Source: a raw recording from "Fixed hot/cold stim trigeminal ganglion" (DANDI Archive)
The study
Larval zebrafish are imaged by two-photon microscopy while flowing water is warmed and cooled in a fixed sequence, to ask how neurons of the trigeminal ganglion (somatosensory neurons of the head) respond to hot and cold. The description also names the lateral hypothalamus.

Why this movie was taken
It is one of several planes per fish, each with its own run; it was not chosen for what it shows. Fish 47, 6 days post fertilisation, nac -/-; Elavl3-H2B:GCaMP6s. The grey signal is a calcium indicator in neuronal nuclei, brighter as calcium rises. Single plane (index 2) aimed at the trigeminal ganglion; neighbouring brain and ganglia may be included, and nothing is labelled. 198 frames, 0-1073 s, 5.4 s (13 raw frames) averaged each, so brief events are blurred. Pixels 0.434 µm; field about 167 µm. Smoothed, fixed contrast, no motion or bleaching correction; shifts sideways or in depth can mimic activity. 'vglut' in the file name may mean a second label. Water: 25.1 °C at 0 s, 20.8 at 91, 25.3 at 153, 29.3 at 186, 32.4 at 247, 30.7 at 338, 20.5 at 444, 19.5 at 512, 24.5 at 556, 25.9 at 640, 31.3 at 691-745, 24.9 at 876, 19.3 at 979, 27.7 at 1038, 27.9 at 1073.

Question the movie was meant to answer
Does nuclear fluorescence change with water temperature, and if so in which cells and when?

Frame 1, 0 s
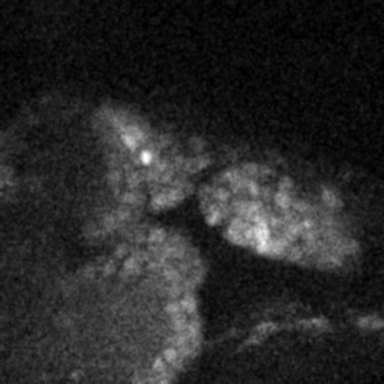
The trigeminal ganglion is a cluster of sensory neurons beside the hindbrain. Each neuron sends one axon branch to the skin of the head and another into the brain, so the cells can carry temperature, touch and chemical irritation inward. In other zebrafish work, subsets of these neurons respond to heat, partly through channels such as TRPV1; how cold is encoded is less settled. Warming or cooling the skin should open or close channels in the endings, change firing and let calcium into the soma. The nuclear GCaMP6s reports that calcium slowly and with smoothing, so it suits sustained responses better than single spikes.

The compact oval of packed nuclei, about 70 µm long and separated from the brain by a dark gap, is probably the trigeminal ganglion, though nothing labels it. The brain's nuclei form a rind around a dimmer, nucleus-poor core, probably neuropil. A wedge of cells lies between them and could be brain or another ganglion.

The water is at 25.1 °C, before the first cooling. A patch along the ganglion's brain-facing edge and one nucleus in the wedge are brightest. That may mean higher resting calcium, but stronger indicator expression or better focus would look the same; only change over time can tell them apart.

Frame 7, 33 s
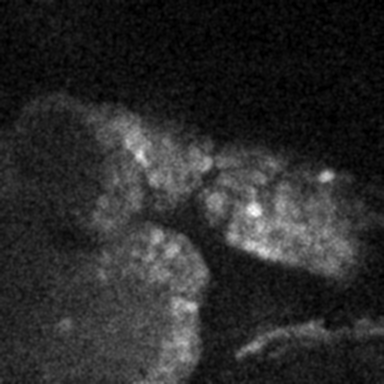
The fish has probably settled into a slightly different depth, so most of this change need not be neural activity. The ganglion's outline and nuclear pattern are redrawn along with the brain rind and wedge, mostly over the first 20 s, and a band of cells now links wedge and ganglion on the skin side.

A few nuclei stand out against that shift. One inside the ganglion emerges by about 11 s and is still bright at 33 s, after the tissue has largely steadied. That would fit sustained firing holding calcium high, but a bright nucleus that moved into focus would also stay bright. Near the outer edge, one nucleus is bright at 11 s and gone by 16 s, and another lights about 8 µm away by 33 s; they are probably different cells. The wedge's bright nucleus at 0 s likewise gives way to a neighbour at 11–16 s.

The ganglion as a whole does not brighten. Cooling may have begun, but nothing here can yet be tied to it.

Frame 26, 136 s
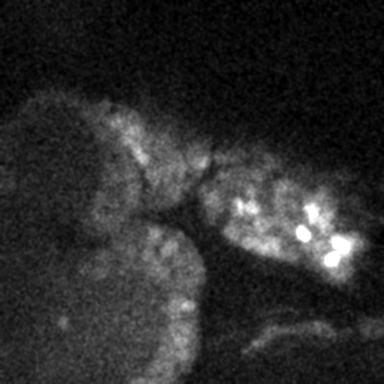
Several trigeminal neurons have just taken up a large calcium load, and they did so as the water rewarmed rather than while it cooled. At 131 s the ganglion's end far from the brain is quiet; at 136 s at least four nuclei or tight groups there are saturated, and a cell beside the steady inner nucleus has lit with them. The brain barely changes and neighbouring ganglion cells stay dim, so joint firing is likelier than a depth change alone, although the tissue also slides by about 1 µm in this step.

The water was near 21 °C at 91 s and is now near 25 °C, so these cells may sense warming or fire on release from cold. A struggle that stimulated touch or nociceptive neurons would also fit, and zebrafish trigeminal neurons show strong spontaneous calcium peaks (PMC10423815). A repeat at later warmings would help decide.

During the cooling, single cells flared instead. One nucleus on the ganglion's skin side is saturated at 54-60 s and gone by 65 s. A wedge nucleus is bright at 82-87 s, dimmer, bright again at 103-109 s and gone by 114 s as rewarming proceeds. That could be a cold response, but a nucleus there was also bright at 11-16 s, near 25 °C. The inner nucleus stays bright through most of the cooling, so cooling does not obviously drive it.

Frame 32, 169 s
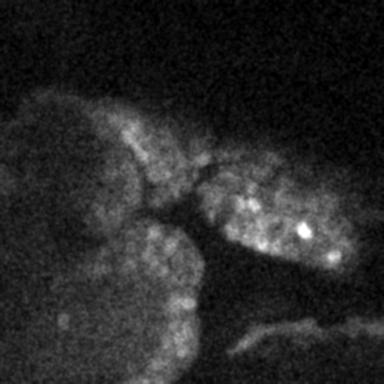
The far-end trigeminal neurons fall silent even though the water keeps warming, so these cells do not simply follow temperature. From saturation at 136 s most are much dimmer by 142 s, and the group is back near baseline by 147-153 s. Nuclear calcium can clear that fast: a nuclear GCaMP3 fell by half in about 2 s after short spike trains in cultured cells (PMC4244806), though GCaMP6s is slower and a depth shift may have helped.

At 158 s much the same group returns, dimmer, together with the cell beside the steady inner nucleus, then fades again by 163 s. A second joint burst explains this most simply. Other planes recorded in this fish show the same end of the ganglion dark between equally brief flashes, so a store of permanently bright cells drifting through focus is an unlikely source. The tissue does move by about half a micrometre at 158 s, so a struggle could be the trigger.

At 169 s, near 28 °C, one of those neurons is intensely bright and a second moderately so, while their former partners stay dim. The cells can therefore be active separately. That selectivity could be a warm response, but the nearby tissue strip has shifted again. The brain shows no matching rise.

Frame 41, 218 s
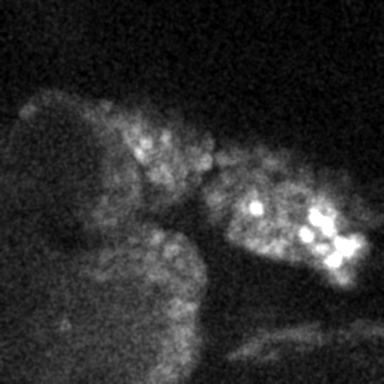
The far-end trigeminal neurons fire as a group twice more, at 191 s near 29 °C and at 218 s near 30 °C, with silence in between. The pair bright at 169 s is gone by 174 s. At 191 s the whole group is saturated, and the cell beside the inner nucleus lights with it, as at 136 s. The fall is uneven: most nuclei are near baseline by 202 s, while one stays bright until 202 s and fades by 207 s. Such graded, cell-by-cell loss fits calcium clearing after a joint burst better than the whole group leaving focus. The burst at 218 s is the largest yet, and most of the ganglion and brain stay dim.

Heat could be driving these bursts, but much the same group was bright near 25 °C at 136 s, so heat is not required.

Two wedge neurons respond differently. One toward the brain and one near the skin begin to brighten around 185-191 s, above 29 °C, and keep gaining through 207-218 s without flashing. These are the better warmth candidates, though the tissue is sliding by a micrometre or so meanwhile.

The inner nucleus, faint at 174-180 s, recovers by 191 s and is saturated at 218 s; warming or depth could contribute.

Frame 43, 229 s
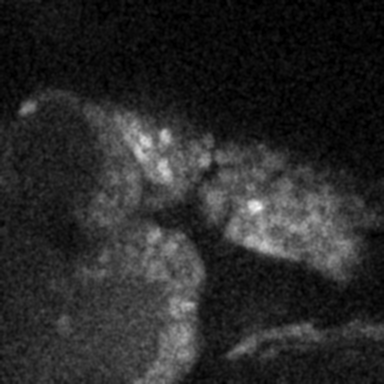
The far-end trigeminal neurons end their burst while the water is still warming past 31 °C, so their signal again fails to follow temperature. By 223 s the group is dimmer and the fall is uneven: one of the saturated pair stays intense while its partner drops sharply. Calcium falling at different rates in different cells would look like this. By 229 s no bright nucleus remains. The tissue slides by nearly 1 µm in that second step, so a focus change may speed the loss, but the earlier, uneven fall happened with the brain rind almost still.

The inner nucleus stays saturated to 223 s and dims by 229 s, again without matching the rising temperature.

In the wedge, the nucleus toward the brain and the one near the skin remain clearly brighter than before the warming, although both waver as the tissue slides. Their gain began about 40 s ago, near 29 °C, and has outlasted a complete far-end burst, so it is not simply a product of this latest shift. A sustained response to warmth is a real possibility; it needs to hold on the hot plateau and repeat.

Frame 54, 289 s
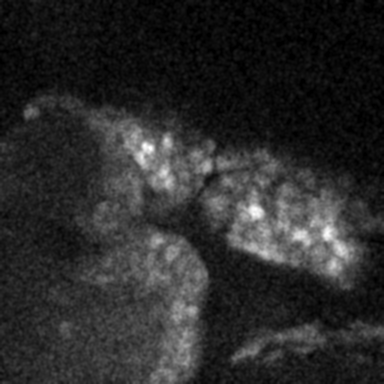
Two wedge neurons now hold a high calcium signal on the hot plateau, and the inner trigeminal neuron peaks with them. The wedge pair, already rising through the warming, is bright from about 240 s and stays so to 289 s. The tissue has become almost still, so sustained warmth-driven firing is the likeliest reading so far. No similar rise spreads through the rest of the brain.

The inner nucleus brightens stepwise from 234 s to saturation at 261-267 s, while the ganglion's outline and neighbours change little. The water peaked near 32.4 °C around 247 s, and a lag of some 15-20 s suits slow nuclear GCaMP6s. However, this cell also stayed bright through cooling, so it may simply be spontaneously active. It dims slightly by 278-289 s with the water still above 31 °C, which could be adaptation or ordinary fluctuation.

A second ganglion nucleus nearer the far end is bright at 251 s and gone by 261 s, a brief burst.

At 289 s the far-end group fires again, more weakly than at 218 s. Neighbouring wedge and rind move by less than 0.1 µm in this step, so neither a struggle that displaces the head nor a change of plane is needed: the cells themselves are firing.

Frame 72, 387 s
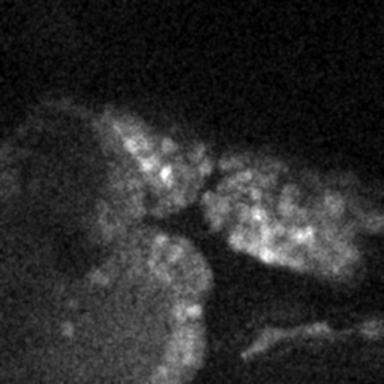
As the water cools, the two warm-responding wedge neurons lose their calcium signal while a different set of cells gains it. The wedge pair stays bright through the plateau to about 349 s and has fallen roughly halfway by 370-381 s, near 27 °C. Rising in warmth and falling with cooling is what thermosensitive or heat-relaying neurons should do.

As cooling starts, another wedge nucleus is nearly saturated by 343 s and stays bright. The ganglion's brain-facing edge follows from 343 s to 370 s, and a rind nucleus by 365 s. A close pair of ganglion cells nearer the far end also emerges by 387 s. These could be cooling responses, but the nuclear pattern changes with them, so drift in depth could contribute; the next cooling must test them.

The inner trigeminal neuron peaks again at 310-321 s and is only moderately dimmer by 387 s, near 26 °C, so it is not clearly warmth-driven.

The far-end neurons fire at 300 s, weakly at 321 s and strongly at 332 s, clearing over the next 10 s. The tissue moves by less than 0.1 µm at 300 and 332 s, so these are bursts rather than cells crossing the plane. All occur near 31 °C, yet with silences between, so steady heat permits bursts without setting each one. The group is silent from 343 s.

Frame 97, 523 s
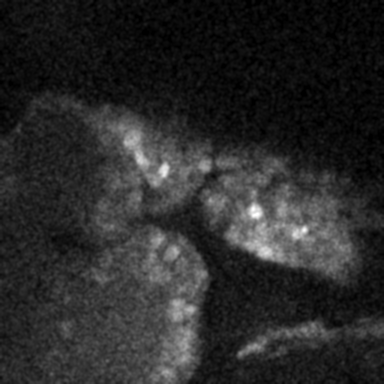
A few neurons carry high calcium through the cold, while the ganglion as a whole does not switch on. A close pair of trigeminal cells nearer the far end becomes intense by 398-441 s as the water falls from 25 to 21 °C, then fades partly by 523 s, near 20 °C. That looks more like a response to cooling, with adaptation, than a report of absolute cold. The nucleus at the ganglion's centre dips at 398-403 s, brightens again by 430 s and stays bright to 523 s. It is probably the inner neuron followed earlier, so simple warmth drive is wrong for it; ongoing activity fits better.

A ganglion cell on the skin side flashes at 392 s, then is saturated at 430 s, still bright at 436-441 s and gone by 452 s. Its neighbours barely change, so repeated bursts during rapid cooling are plausible.

The wedge nucleus stays bright but fluctuates, so it remains a cooling candidate. The ganglion's brain-facing edge is brightest near 403-419 s and, like the rind nucleus, fades by 523 s, which weakens the idea that steady cold sustains them. The warm-responding wedge pair stays dim through the cold.

The far-end group does not fire once, and has been silent since about 343 s. The tissue is steady, so this is probably real silence in cool water.

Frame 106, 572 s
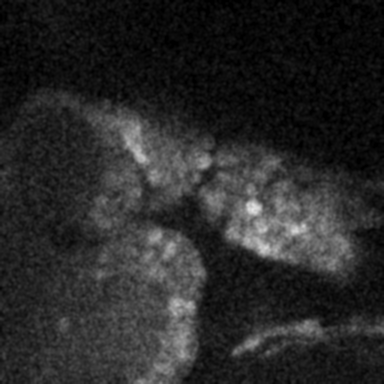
The wedge neuron flagged as a cold candidate loses its calcium signal as the water rewarms, the clearest support yet for a cold-linked response. Its nucleus, bright at 523 s, is dimmer by 534 s, only faint at 539–545 s and gone by 556 s, with the water back near 24.5 °C. A small depth shift blurs the brain rind's nuclei over 534–545 s, but their earlier pattern largely returns by 556 s while the wedge nucleus does not. Calcium falling as cold drive ends would fit, and a wedge nucleus also faded around the first rewarming. However, its wedge neighbours have merged into a band, so local movement out of plane remains possible.

In the ganglion, the central nucleus stays bright throughout, so neither cold nor rewarming switches it off. A close pair nearer the far end dims and recovers along with the shift, probably through focus.

The far-end group does not return, so this rewarming gives no support to firing on release from cold, although those cells may be out of plane.

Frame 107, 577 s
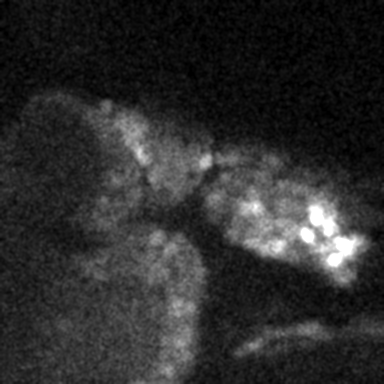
The far-end trigeminal neurons fire together again, with about five nuclei or tight groups going from undetectable to saturated in one 5 s step. The water is near 25 °C, changing little by now, so a sudden temperature step is an unlikely trigger. Much the same group lit near 25 °C at 136 s, also after cold, so my statement at 572 s that this rewarming gave no support to firing on release from cold was premature.

The tissue has moved as well: the brain rind slides by nearly 1 µm, and the rind and wedge lose some nuclear detail. Permanently bright cells brought into the plane are still unlikely, because no such cells are seen at this end in the other planes examined from this fish, and because the same group has fired with the tissue still. A struggle that stimulates touch or nociceptive neurons while shifting the head fits this event well. So does spontaneous firing, which is strong in zebrafish trigeminal neurons (PMC10423815).

The central nucleus appears broader because the cell beside it has lit, as at 136 and 191 s, so that neighbour probably belongs to the same co-active set. The ganglion's far end seems to bulge partly because dim cells at its tip brighten too. The brain shows no matching rise.

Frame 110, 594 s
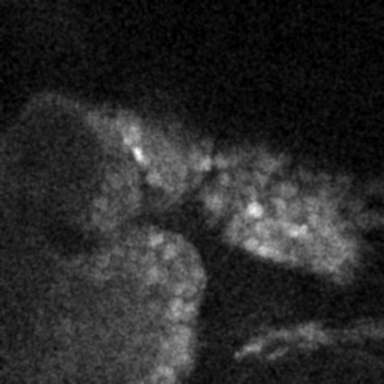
The far-end trigeminal neurons go from saturated to undetectable while the water stays near 25 °C, so neither their firing nor its end follows temperature. At 583 s the group is even fuller, with at least one more nucleus bright at the tip, so the burst lasts into a second 5 s interval. By 588 s only dimmer nuclei and a diffuse glow remain, and by 594 s the group is back near baseline. This two-step fall fits calcium clearing after firing stops. The ganglion's far end keeps its bulged outline at 588 s, so the cells have dimmed before the shape changes; the outline then smooths as the last glow goes. A small depth change could still have added to the loss.

The central nucleus is compact again and still bright. Its broadening at 577 s is best explained by the brief activity of its neighbour. In the wedge, a nucleus on the brain-facing border brightens gradually, without a temperature step to explain it; activity or focus could.

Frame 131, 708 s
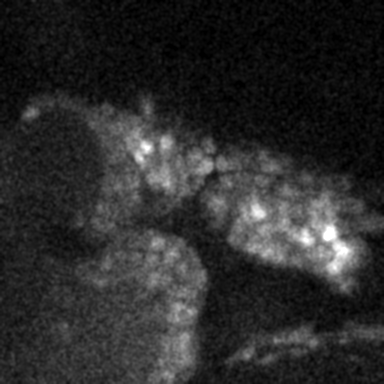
Warming lights the same two wedge neurons that responded to the first heating, which makes them the strongest heat candidates. Dim through 654 s, the one near the skin passes half its rise by 670 s and its partner toward the brain by 686 s, with the water at 30-31 °C. Both are still bright at 708 s on the 31.3 °C plateau. During the first warming they rose past about 29 °C, so the threshold and lag are similar. The tissue slides and changes focus around 670-681 s, but the signal lasts well after it settles.

The far-end trigeminal neurons behave quite differently, bursting rather than holding. They stay undetectable through 664 s, are intense at 670 s near 30 °C, gone by 675 s, and fire again at 708 s. The tissue moves by about half a micrometre at 670 s but by less than 0.1 µm at 708 s, so the second burst cannot be put down to displacement. The group's bursts so far fall in rewarming or warm phases, never clearly in cooling. Warming may excite them, or provoke struggles that do.

The central nucleus remains bright, without a clear temperature dependence.

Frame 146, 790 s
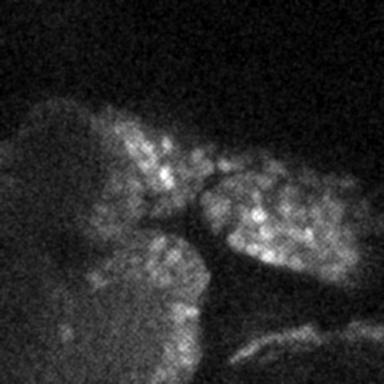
The far-end trigeminal neurons keep bursting on the warm plateau and fire once more as cooling begins, so their activity is not confined to warming. After 708 s the group dims by 714 s, brightens partly at 719-724 s and is near baseline by 730 s; a weak glow returns at 752 s. At 784 s, with the water down to about 29 °C and falling, the whole group is saturated again, together with the cell beside the central nucleus. It is gone by 790 s. The surrounding tissue moves by less than 0.1 µm before and after that burst, so calcium really rose and cleared within seconds. The water is still warm, so a warm state rather than rising temperature could favour these bursts.

The two warm-responding wedge neurons stay bright to 779 s and begin to fade by 784-790 s, as they did at the first cooling.

As cooling begins, another wedge nucleus brightens by 773 s, the ganglion's brain-facing edge from 779 s and a rind nucleus by 784 s. A similar set brightened at the start of cooling around 343-370 s, which strengthens the cooling link. A temperature-linked depth drift could repeat as well. The ganglion's central nucleus stays bright.

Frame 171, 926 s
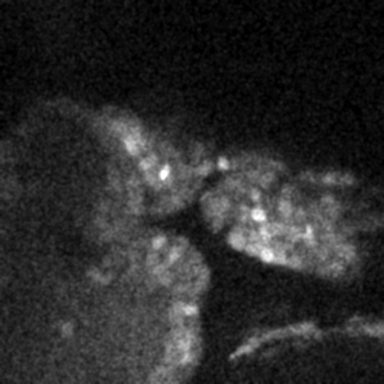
The wedge neuron that brightened as cooling began stays active through the cooling but flickers, so it is not simply reporting how cold the water is. Its nucleus is bright to 844 s, dim at 855-861 s, bright at 866-877 s, dim at 882 s, bright at 888-893 s, and dim again before it is nearly saturated at 920-926 s, near 21 °C. Repeated bursts on a raised level of activity fit this better than one adaptation followed by renewed drive. Small depth shifts may add to the flicker, but the tissue is comparatively steady. A bright wedge nucleus also accompanied the earlier cold phases.

The warm-responding wedge pair has meanwhile lost half its signal by about 822-828 s, near 26 °C, and continues to fade, again the opposite pattern.

The ganglion's central nucleus stays bright. Its brain-facing edge remains high from about 800 s onward, with a dip near 861-882 s, so it is raised in cool water without growing steadily with the cold. A cell where the skin side meets the wedge flares to saturation at 888 s and is dim by 899 s, a brief burst.

The far-end group never fires in this interval, a silence much like that of the previous cooling.

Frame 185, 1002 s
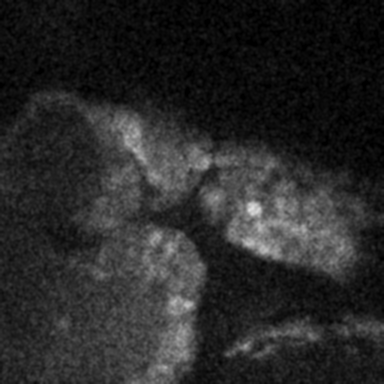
The wedge's cooling-linked neuron stays active down to the coldest point and switches off as rewarming starts. Its nucleus drops after 926 s, fluctuates at an intermediate level to 964 s and dips at 970-975 s, but is nearly saturated again at 980 s, with the water at its 19.3 °C minimum. It then fades at 986 s and can no longer be picked out by 997 s, near 22 °C. A wedge nucleus also went dark during both earlier rewarmings, so the link with cooling or cold now rests on three cycles. The fluctuation suggests bursts, not a steady readout of temperature.

A different wedge neuron, beside the ganglion, is bright at 970-986 s and fades by 1002 s. It could be a cold response, but it also lit at 828 s near 26 °C, so extreme cold is not required.

The ganglion's brain-facing edge stays high through the cold and falls sharply between 991 and 997 s, as it did at the previous rewarming. Nuclear detail softens and the tissue begins to slide as rewarming starts, so a shift in depth could contribute to these losses.

The central nucleus stays bright throughout. A nucleus toward its far end on the skin side stands out at 948-975 s, then fades. The far-end group remains undetectable early in this rewarming.

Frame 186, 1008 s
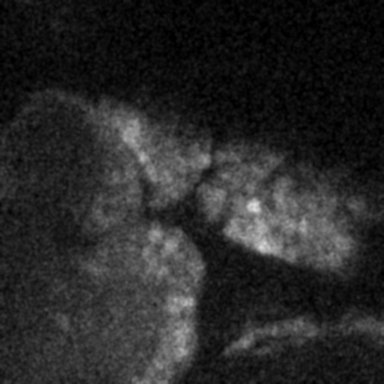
The ganglion shows no clear calcium response as the water rewarms from about 23 to 25 °C; most of what changes over these 5 s is probably the tissue settling at a slightly different position or depth. The nuclear pattern is redrawn together in ganglion, wedge and brain rind: the tissue slides by about a micrometre, the gap within the ganglion's skin-side part becomes more distinct, and a bright pair of rind nuclei softens. Separate neurons are unlikely to change their firing in such step.

The central nucleus stays bright, again indifferent to the change from cooling to warming. On the brain-facing edge, two bright patches give way to one brighter spot. Local calcium entry could do this, but a different set of nuclei in focus is likelier.

The far-end neurons still do not light up. They fired near 25 °C during or after both earlier rewarmings, so the next half minute is the fairer test of that link.

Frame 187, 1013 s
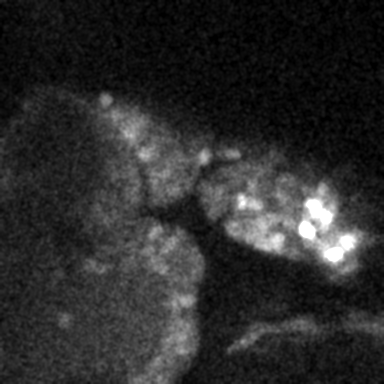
The far-end trigeminal neurons fire again during rewarming: about five nuclei or tight groups go from undetectable to saturated in one 5 s step, with the water near 26 °C. Much the same group fired near 25 °C at 136 and 577 s, so a burst has now followed all three cold phases. Neurons that fire on warming or on release from cold would fit, although bursts near 30-31 °C, and one as cooling began at 784 s, mean this is not their only trigger.

The tissue has slid by about 1 µm in the same step. Compact cells also light at the wedge's edge and along the skin side, and the central nucleus gains a bright neighbour, as in several earlier bursts, including the motionless one at 784 s. These probably form one co-active set. Rewarming may therefore provoke a struggle that excites touch or nociceptive endings across the head, which would explain both the movement and the synchrony. The brain shows no matching rise. Whether the signal fades while the tissue holds this position would help separate calcium decay from movement.

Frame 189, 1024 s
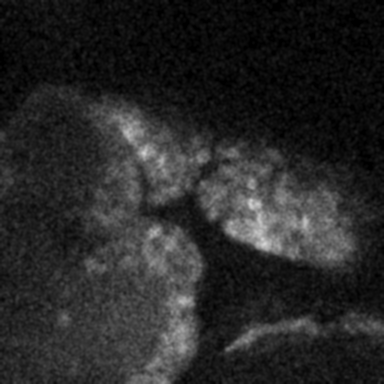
The far-end trigeminal neurons lose their bright signal within about 11 s while the water warms from about 26 to 27 °C, so they are not tracking temperature. At 1019 s the same nuclei are still recognisable and the far end keeps most of its reshaped outline, but all are far dimmer; by 1024 s the group no longer stands out.

The tissue hardly moves between 1013 and 1019 s, by roughly 0.2 µm. The outline test I proposed at 1013 s therefore favours calcium falling after a burst over cells leaving the plane. The drop is quick for nuclear GCaMP6s but not out of reach: nuclear GCaMP3 halves in about 2 s in cultured cells (PMC4244806). The neighbour of the central nucleus and the compact cell at the wedge's edge fade at the same time, as members of one co-active set should. A slight depth shift cannot be excluded, because the central nucleus also dims.

By 1024 s the central nucleus is compact again, and two wedge nuclei on the brain-facing border have stayed bright throughout, without an obvious warming response.

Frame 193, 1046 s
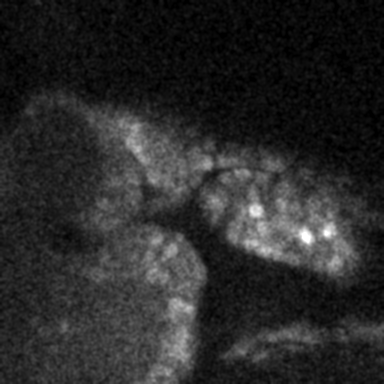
Warming to nearly 28 °C is accompanied by two different signals in the ganglion, neither a whole-ganglion response. On the skin side near the wedge, one site goes from inconspicuous to saturated by 1035 s, resolves into two touching spots at 1040 s, and leaves only dim nuclei by 1046 s. A cell at the same site flashed at 392 s and was saturated at 430 s, while the water was cooling. A recurring neuron or pair of neurons firing brief bursts is therefore likelier than a passing object, and its bursts are not tied to one direction of temperature change.

Toward the far end, a pair brightens more gradually: both appear at 1040 s and by 1046 s one is intense and its partner less so. The intense cell sits where the brightest one stood near 28 °C at 169 s, but its partner is a different cell. So single members of the group can fire apart from the full bursts, and this one may be more easily excited in warm water.

The tissue is sliding back by nearly 1 µm per 5 s, the wedge's bright border nuclei lose definition and the nearby strip blurs, so changing focus probably shapes some of these rises. The brain shows no matching rise.

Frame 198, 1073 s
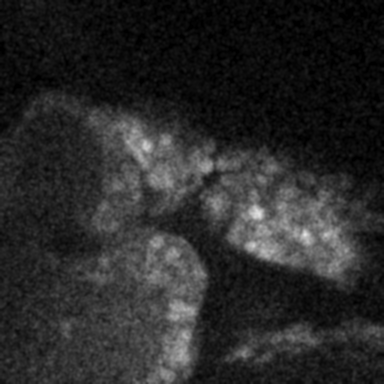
The far-end pair of trigeminal neurons goes quiet while the water dips and returns as it rewarms, though one such cycle proves little. The water falls from about 27 °C at 1046 s to 26.4 °C at 1061 s and recovers to 27.9 °C by 1073 s. The pair disappears by 1051 s, stays inconspicuous through 1062 s, and returns at the same sites at 1068 s with a third nucleus toward the ganglion's tip. It dims again by 1073 s while warming continues, so it does not follow temperature from moment to moment. Brief bursts fit; small shifts of the settling tissue may contribute to the first loss.

In the wedge, the two neurons that brightened in both earlier hot phases begin to rise again from about 1051 s and are clearly brighter at 1068-1073 s. This is a third, partial repeat after a spell near 27 °C, weaker than at 30 °C and above, although refocusing probably helps.

The central nucleus stays bright, as it has through most of the temperature changes. The recording therefore ends with two wedge neurons that repeatedly brighten in warm water, a wedge neuron and ganglion edge that brighten in cooling, and a trigeminal group that bursts mainly in warm or rewarming water. None is proven to be thermosensory from one plane.

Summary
Trigeminal neurons carry heat, cold, touch and irritation from the head skin into the brain; firing lets in calcium, which nuclear GCaMP6s reports slowly. Here activity is sparse: most nuclei in the presumed ganglion and the brain rind change little as the water cycles between about 19 and 32 °C. Two neurons in the wedge beside the ganglion brighten in both hot phases, fade with cooling and begin to rise again at the end. Another wedge neuron and the ganglion's brain-facing edge brighten as cooling begins and go dark on rewarming. A group at the ganglion's far end fires in brief joint bursts, strongly at 136, 158, 191, 218, 332, 577, 670, 708, 784 and 1013 s and more weakly at 289, 300 and 719-724 s. Each clears within about 5-15 s. At 289, 300, 332, 708 and 784 s the surrounding tissue moves by less than 0.1 µm, so these are calcium events rather than cells crossing the plane. A central neuron stays bright through most of the recording.

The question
Yes, in a few cells. The wedge pair follows temperature best (correlations about 0.8, higher with a lag of about 20 s): it rises above about 29 °C at 191-207 and 670-686 s and falls by half near 26-28 °C at 370-381 and 822-828 s. Similarly placed pairs do the same in two other planes of this fish, which makes drift an unlikely cause. The cooling-linked wedge neuron is bright, with flicker, at 343-523 and 773-980 s and dark by 556 and 997 s; the edge does much the same, fading partly in the first cold. Depth drift linked to temperature remains possible for these. The far-end bursts all occur near or above 25 °C in this plane, including one after each cold phase, but also at 784 s as cooling begins, and in another plane of this fish near 21-22 °C during cooling. They are not a temperature readout. The central neuron is bright both cold and warm.

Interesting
1. The far-end neurons fire together. Sensory neurons need a common cause for that: a shared skin territory, a struggle, or the strong spontaneous activity known in zebrafish trigeminal neurons (PMC10423815). I am fairly sure of the joint firing, unsure of its cause; some cells could also belong to the adjoining lateral line ganglion. Filming the tail, then repeating under paralysis and with gentle touch at constant temperature, would separate these.

2. The clearest warm responses lie in the wedge, not in the presumed trigeminal ganglion. The repetition is clear; whether these cells are sensory or receive thermal input in the brain is a guess. An anatomical label, plus a TRPV1 reporter (zebrafish Trpv1 senses heat from about 25 °C, PMC8197303), would tell.

3. The central neuron's signal persists through heating and cooling. It could fire tonically, overexpress the indicator or be unhealthy. Persistence is fairly certain, its meaning is not. Patch recording, silencing with tetrodotoxin and imaging the same fish the next day would distinguish these.

